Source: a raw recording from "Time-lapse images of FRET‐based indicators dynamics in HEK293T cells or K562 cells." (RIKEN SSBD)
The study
Clustered protocadherins are cell-surface adhesion proteins involved in neuronal self-recognition. Two separately transfected populations of live human HEK293T cells were mixed and imaged 24 h later. One expresses a mouse γB2γA3 chimera (γB2 with domains EC2-EC3 from γA3) with the donor mTurquoise2 in EC1; the other expresses γB2 with the acceptor Venus in EC5. Both lack the intracellular domain and have optimized linkers.

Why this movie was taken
It is one of a collection of one-minute close-ups of single donor-acceptor contacts, comparing original with optimized linkers and matched with mismatched pairs; this is a mismatched pair. Top, cyan: donor (405 nm excitation). Bottom, yellow: the same field, acceptor excited directly at 515 nm, not a FRET channel. Single confocal plane, 27.6 x 7.2 µm, 0.046 µm per displayed pixel; 60 frames, about 1.03 s apart, 0 to 60.9 s. Between frames 10 (9.2 s) and 11 (10.3 s), a 515 nm pulse was aimed at an undrawn 2.8 µm circle, about 70% from the left and 42% from the top of each panel, to bleach Venus. Donor brightening there would indicate FRET. Lightly smoothed, enlarged 3x; fixed contrast per channel; no drift or fading correction. Temperature unknown.

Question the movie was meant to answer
Does donor signal at the targeted part of the contact change after the pulse, and how does each channel behave there and elsewhere over the minute?

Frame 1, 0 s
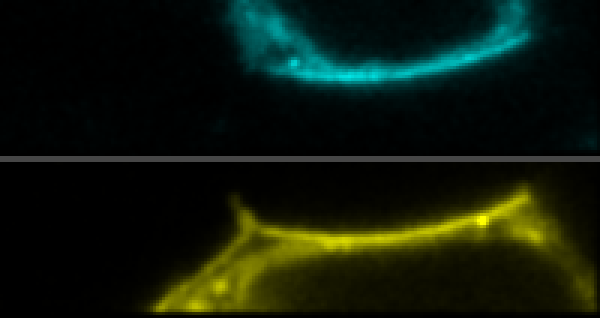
Two HEK293T cells press against each other, each displaying its own protocadherin. The upper cell carries the γB2/γA3 chimera with mTurquoise2, and the lower cell carries γB2 with Venus. From other work, clustered protocadherins bind across cells as antiparallel dimers, EC1 to EC4 and EC2 to EC3, which would bring a donor in EC1 close to an acceptor in EC5. Here EC2-EC3 come from different isoforms, so recognition should be weak or absent. Bleaching Venus tests this: if donors were passing energy to it, they should brighten locally.

Both proteins now line a shared, curved contact roughly 13 µm long, and Venus also marks the lower cell's flanks. The contact line is bright in both channels, but this does not show binding, because light microscopy cannot separate apposed membranes from bound dimers, and neighbouring internal membranes may add signal. The donor's broader band and inner strand are probably ER or nuclear envelope around the dark, probably nuclear, interior. Bright puncta in either cell may be vesicles or small clusters of protein; one Venus punctum lies on or just beneath the contact, to the right of the target. The target falls on a fairly even stretch where both proteins are present, still unbleached, so any FRET there remains unknown.

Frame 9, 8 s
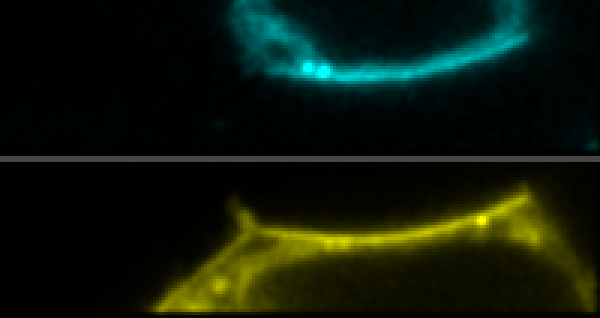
The donor cell is moving bright packets of mTurquoise2-tagged chimera near the left part of the contact, while the contact itself holds steady. One punctum stays almost still for about 5 s, then shifts roughly half a micrometre toward the contact's middle. Beside it, a second begins as a diffuse patch at about 5 s, sharpens by 7 s and ends as a bright spot just inside the membrane. Appearing this fast, it is probably a vesicle entering the focal plane, perhaps carried along the cytoskeleton, rather than newly made protein or a cluster assembling in the membrane. Neither punctum is seen to fuse with the surface, and whether they are secretory or endocytic is unknown.

This brightening is not FRET: it precedes the pulse, lies about 4 to 5 µm from the target, and has no matching loss of Venus. Venus along the contact, including its punctum there, barely changes, so the targeted stretch offers a fairly stable baseline.

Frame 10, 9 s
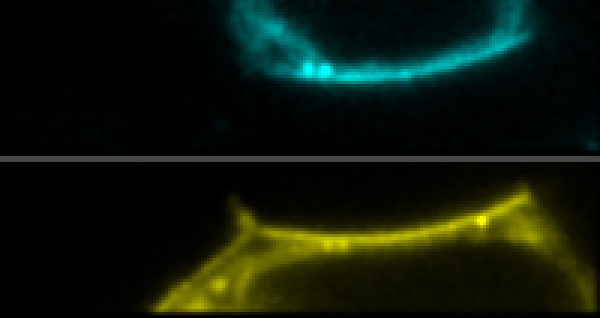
Neither cell visibly reorganises the contact in this last second before the pulse, so this frame is the final unbleached reference. The chimera and Venus-tagged γB2 keep the same curved line, and Venus along the target is as continuous as before.

In the donor cell, the two bright packets stay side by side just inside the membrane without clearly advancing, merging or dispersing. They are probably vesicles that are paused or tethered, though one second is too short to tell. Venus shows no matching pair at their position, which fits cargo held within the donor cell rather than protein clustered across the contact.

A faint donor spot at the left part of the target looks slightly sharper, but it was already there and the change is no larger than frame-to-frame flicker. Since it precedes the pulse, any later brightening should be judged over the whole targeted stretch, not from this spot.

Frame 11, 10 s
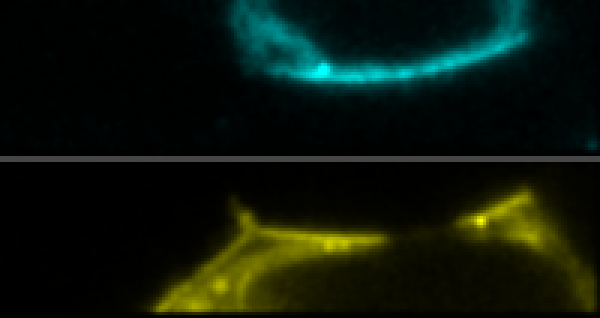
The pulse has destroyed Venus fluorescence on γB2 along the targeted stretch, leaving about 15% of the signal over a gap about 3.7 µm wide at half depth, wider than the 2.8 µm circle. The protein itself is presumably still there, its fluorophore bleached. The chimera line stays continuous across the gap, so the contact has not separated. Venus persists on both sides, including the punctum just beyond the right edge, though the contact line to the left of the gap also dims by 5 to 10%.

The acceptor is now largely removed, yet mTurquoise2 facing it stands only about 3% above its pre-pulse mean, barely beyond its frame-to-frame scatter of about 1%. Matched γB2 pairs filmed the same way brighten by roughly 20 to 30% at this moment. Little or no energy was therefore passing between the proteins here, as expected if the mismatched EC2-EC3 domains prevent binding. A small FRET change could still be hidden, and lack of FRET alone does not rule out binding.

About 5 µm away, one of the two donor packets has vanished while its neighbour remains. It probably left the focal plane or joined its neighbour, and this does not report FRET.

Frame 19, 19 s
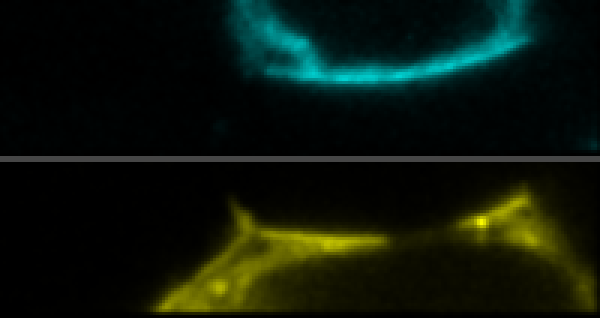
The γB2 around the bleached stretch is hardly exchanging with it. Nine seconds after the pulse, the Venus gap is as wide as before, its left edge has not blurred, and signal at its middle has risen only from about 14 to 17% of the original. A freely diffusing membrane protein would probably have blurred that edge by about a micrometre, so γB2 appears slow or confined here. Crowding or same-cell protocadherin assembly might hold it, but this does not show binding across the contact.

Opposite the gap, mTurquoise2 now averages about 4 to 5% above its pre-pulse level. The rise is patchy: it is small at the target's middle, and the unbleached contact just to the right has brightened about as much. That fits the donor membrane shifting slightly better than release from FRET, although a very small FRET component cannot be excluded.

In the donor cell, the remaining bright packet blurs into the contact at 11 to 12 s, then moves inward, dims and is gone by about 18 s. It more likely left the focal plane than fused, though a faint one-frame brightening of the adjoining contact at 12 s means fusion cannot be excluded. The internal donor-bearing strand bends more sharply where it meets the contact, probably ER or nuclear envelope remodelling.

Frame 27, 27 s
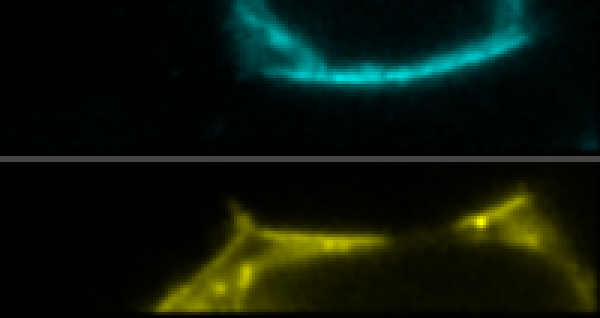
The γB2 outside the bleached stretch still has not visibly refilled it, 17 s after the pulse. Its gap remains about 3.7 µm wide with a distinct left edge, which strengthens the case for slow or confined protein. The mTurquoise2 chimera opposite stays about 4 to 5% above its pre-pulse mean, in shifting patches, without climbing further. The unbleached contact to the right is raised by a similar amount, so this is still no clear sign of FRET.

The donor cell keeps remodelling its interior. A swelling on the inner strand, visible from about 19 s, sharpens into a bright packet at 22 s and moves about 0.4 µm toward the contact by 24 s. At 25 s it is a faint spot near the contact, while a second faint spot lies farther up the strand. By 27 s the visible packet sits about 1.4 µm farther inward, so it may be the same packet returning or a different one. No delivery to the contact is seen. The strand's sharp bend has also relaxed, so that earlier deformation was reversible.

Independently, the Venus cell gains an elongated bright spot beside its dark interior, building from about 23 s. It is probably a vesicle or tubule entering focus, well away from the target.

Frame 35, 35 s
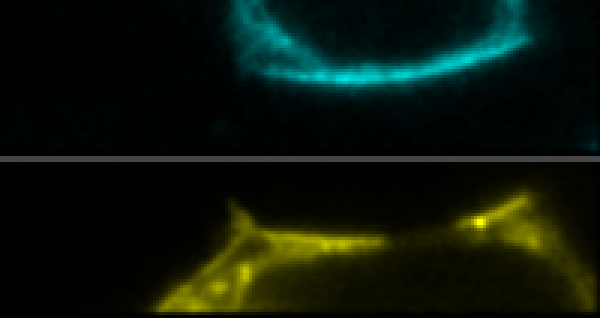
The γB2 in the lower cell remains slow to mix: about 25 s after the pulse, the Venus gap is still roughly 3.7 µm wide and its left end has not moved. A typical freely diffusing membrane protein (about 0.1 µm²/s in other cells) would by now have partly refilled it, so most γB2 here is probably held in place, though what holds it remains unknown. The mTurquoise2 chimera opposite keeps its small, patchy elevation of about 5% over the pre-pulse level, and the neighbouring unbleached contact shows much the same, so the change does not mark the bleached stretch.

In the donor cell, the packet on the inner strand stops moving inward. It is innermost at 28 to 31 s, sharpens around 32 s and ends about 0.6 µm back toward the contact, more like short back-and-forth motion than steady transport.

In the Venus cell, a dark pocket that has been present in the left corner since the start, between the contact and the flank, widens from about 0.3 to 0.55 µm². Internal Venus-bearing membranes, perhaps ER, have probably drawn back around it, while the surface outline stays put.

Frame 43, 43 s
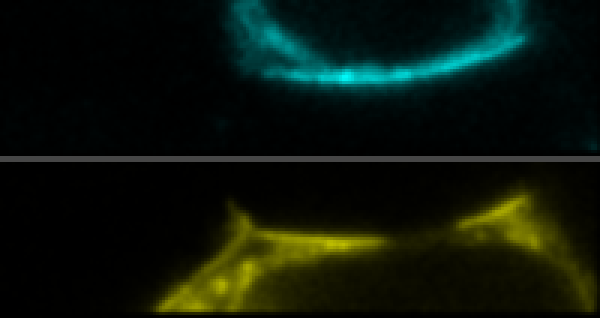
The γB2-Venus cell abruptly mobilises the punctum that had sat at the contact beside the bleached stretch since the start. It stays within about 0.3 µm through 40 s, moves about 0.7 µm along the contact, away from the gap, by 42 s, and is gone by 43 s. A long pause followed by so quick a move suits a tethered vesicle just under the membrane being released, perhaps onto a motor, better than a cluster bound across the contact, though a mobile surface cluster is possible. No matching donor spot moves with it. The contact line does not brighten beyond scatter where it vanishes, so it more likely left the focal plane than fused.

Surface γB2 contrasts with this: 33 s after the pulse the gap is no narrower than its original 3.7 µm, and its right border looks fainter without the punctum, which did nothing to refill it. The mTurquoise2 chimera opposite stays about 5 to 6% above its pre-pulse level, but the unbleached contact on both sides is raised about as much now. Its brightest spot at 43 s lies left of the target, so none of this is a FRET response specific to the bleached stretch.

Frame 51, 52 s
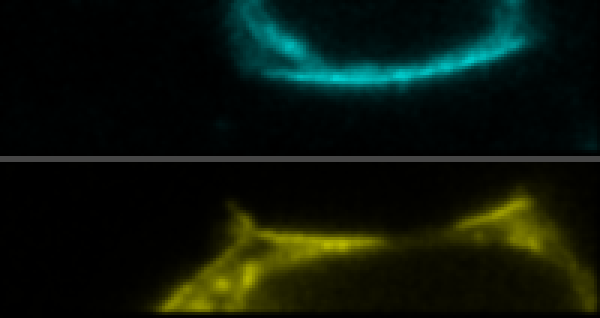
The lower cell's surface γB2 is still held largely in place. At 42 s after the pulse, the Venus gap is no narrower than 3.7 µm and its left end is unmoved, whereas free diffusion at about 0.1 µm²/s would probably have restored about half or more of the signal at its centre.

In the upper cell, the mTurquoise2 chimera keeps redistributing in small patches. The bright patch left of the target fades by 46 s. A spot at the target's left part sharpens at 49 to 51 s, then dims by 52 s, while the target's middle stays near its pre-pulse level. This is probably local membrane or vesicle movement: unquenching would have come at once with the bleach and reached the whole bleached stretch. The small overall elevation of about 5% persists without growing, so there is still no clear sign of FRET.

The packet on the donor cell's inner strand reappears at 44 s and then fluctuates within a few tenths of a micrometre, consistent with cargo or a membrane swelling loosely tethered there rather than transported.

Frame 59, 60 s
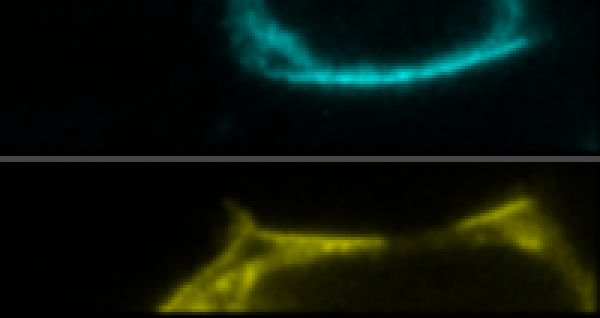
The lower cell ends the minute with its surface γB2 still largely held in place. Fifty seconds after the pulse, the Venus gap has not narrowed from 3.7 µm, and its left end is as sharp as at first. These constructs lack the intracellular domain, so that tail cannot be the anchor. In other work, a related protocadherin without it (γB4) packs into ordered arrays between matched cells (PMC11830823); same-cell assembly through extracellular domains or crowding could act here, but neither is tested.

The mTurquoise2 chimera gathers again into a small spot at the target's left part, clearest from 56 to 60 s and brighter than any seen there before the pulse. The target's middle does not rise with it, so local membrane or vesicle movement is likelier than unquenching. The mismatched pair thus shows no clear FRET, consistent with little cross-cell binding but not proof of none.

In the donor cell, the packet on the inner strand slips about 0.5 µm toward the contact at 53 to 55 s, then fades, and the strand broadens. A dark pocket between strand and contact is visible again, as it was in the first seconds, so internal membranes, probably ER, shift back and forth while the contact holds.

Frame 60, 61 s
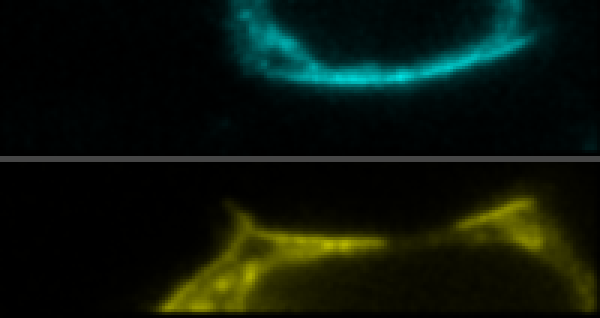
Neither cell visibly changes its contact in this last second, so the result of the minute stands. In the lower cell, surface γB2 still has not refilled the bleached stretch 51 s after the pulse. Venus at the middle of the gap is at about 18% of its original level, against about 14% just after the pulse, and the gap has not narrowed, so most γB2 here probably exchanges slowly or is confined. The unbleached line beside it has itself faded by about a quarter, probably mostly from repeated imaging.

Opposite the gap, the mTurquoise2 chimera keeps its small spot at the target's left part, and the target as a whole remains only about 5% above its pre-pulse level, with its middle unchanged. Loss of the acceptor should have unquenched bound donors immediately and along the whole target, so this still looks like local membrane or vesicle signal rather than FRET. The mismatched pair therefore gives no clear energy transfer, although weak binding could go unseen.

In the donor cell, the dark pocket between inner strand and contact persists, and the strand changes only within flicker.

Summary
Two HEK293T cells share a contact about 13 µm long. The upper cell presents a γB2/γA3 chimera carrying mTurquoise2, and the lower cell presents γB2-Venus. In other work, protocadherins bind across cells through EC1-EC4, with EC2-EC3 mainly setting specificity (PMC5001838), so this mismatched pair should bind weakly or not at all.

Both proteins lined the contact until 9 s. By 10 s the pulse had bleached about 85% of Venus over a gap about 3.7 µm wide at half depth, yet the chimera opposite stayed continuous and changed by only a few percent. The gap did not narrow by 61 s, and signal at its middle rose only from about 14 to 18%, so most surface γB2 there probably exchanges slowly or is confined.

Internal membranes were livelier. Donor packets near the left contact shifted and disappeared by 18 s, and others moved back and forth on the inner strand from about 19 s. A Venus punctum beside the gap moved off along the contact and vanished at 41 to 43 s. These were probably vesicles. The contact itself held throughout.

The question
Donor signal along the target rises by about 3% at the pulse and stays about 4 to 6% above its earlier mean, slightly more than the frame-to-frame scatter of about 1%. Matched γB2 pairs filmed the same way jump by about 20 to 35% at once. Here the rise is patchy, the target's middle hardly changes, and for much of the minute unbleached contact nearby rises comparably, so it cannot be assigned to FRET. Light used to bleach YFP can also brighten some cyan proteins without FRET (PMC3072413); whether it does so for mTurquoise2 is not tested here. A spot at the target's left part recurs at 49 to 51 s and 56 to 61 s, too local and late for unquenching.

Elsewhere, donor patches fluctuate. Venus outside the gap persists but fades by about a quarter along the contact, probably mostly from imaging.

The movie clearly shows how the channels behave, but only partly answers whether the proteins bind: a FRET change of a few percent could be hidden, and binding without FRET is possible.

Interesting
1. γB2 barely refills the gap in 51 s (10 to 61 s) although it lacks its intracellular domain, and its left edge does not blur. Matched and mismatched contacts filmed the same way refill as little, so matching across cells does not seem to be required. Same-cell assembly through extracellular domains or crowding may hold it. I am fairly confident of the slow exchange, not of its cause. Longer FRAP at contacts and free membrane, with same-cell (cis) interface mutants, would test this.

2. The Venus punctum stays within about 0.3 µm for 40 s, moves about 0.7 µm in two seconds, then disappears. It may be a tethered vesicle released onto a motor; confidence is moderate. Faster 3D imaging with endosome markers and nocodazole would help, and a pH-sensitive tag would reveal fusion.

3. A dark pocket in the Venus cell's left corner, present from the start, widens from about 0.3 µm² at 10 to 20 s to about 0.7 µm² at the end; one in the donor cell, between strand and contact, comes and goes. ER may be drawing back, or a vacuole may be shifting through the focal plane. Confidence is low. An ER marker, a fluid-phase dye and z-stacks would distinguish these.

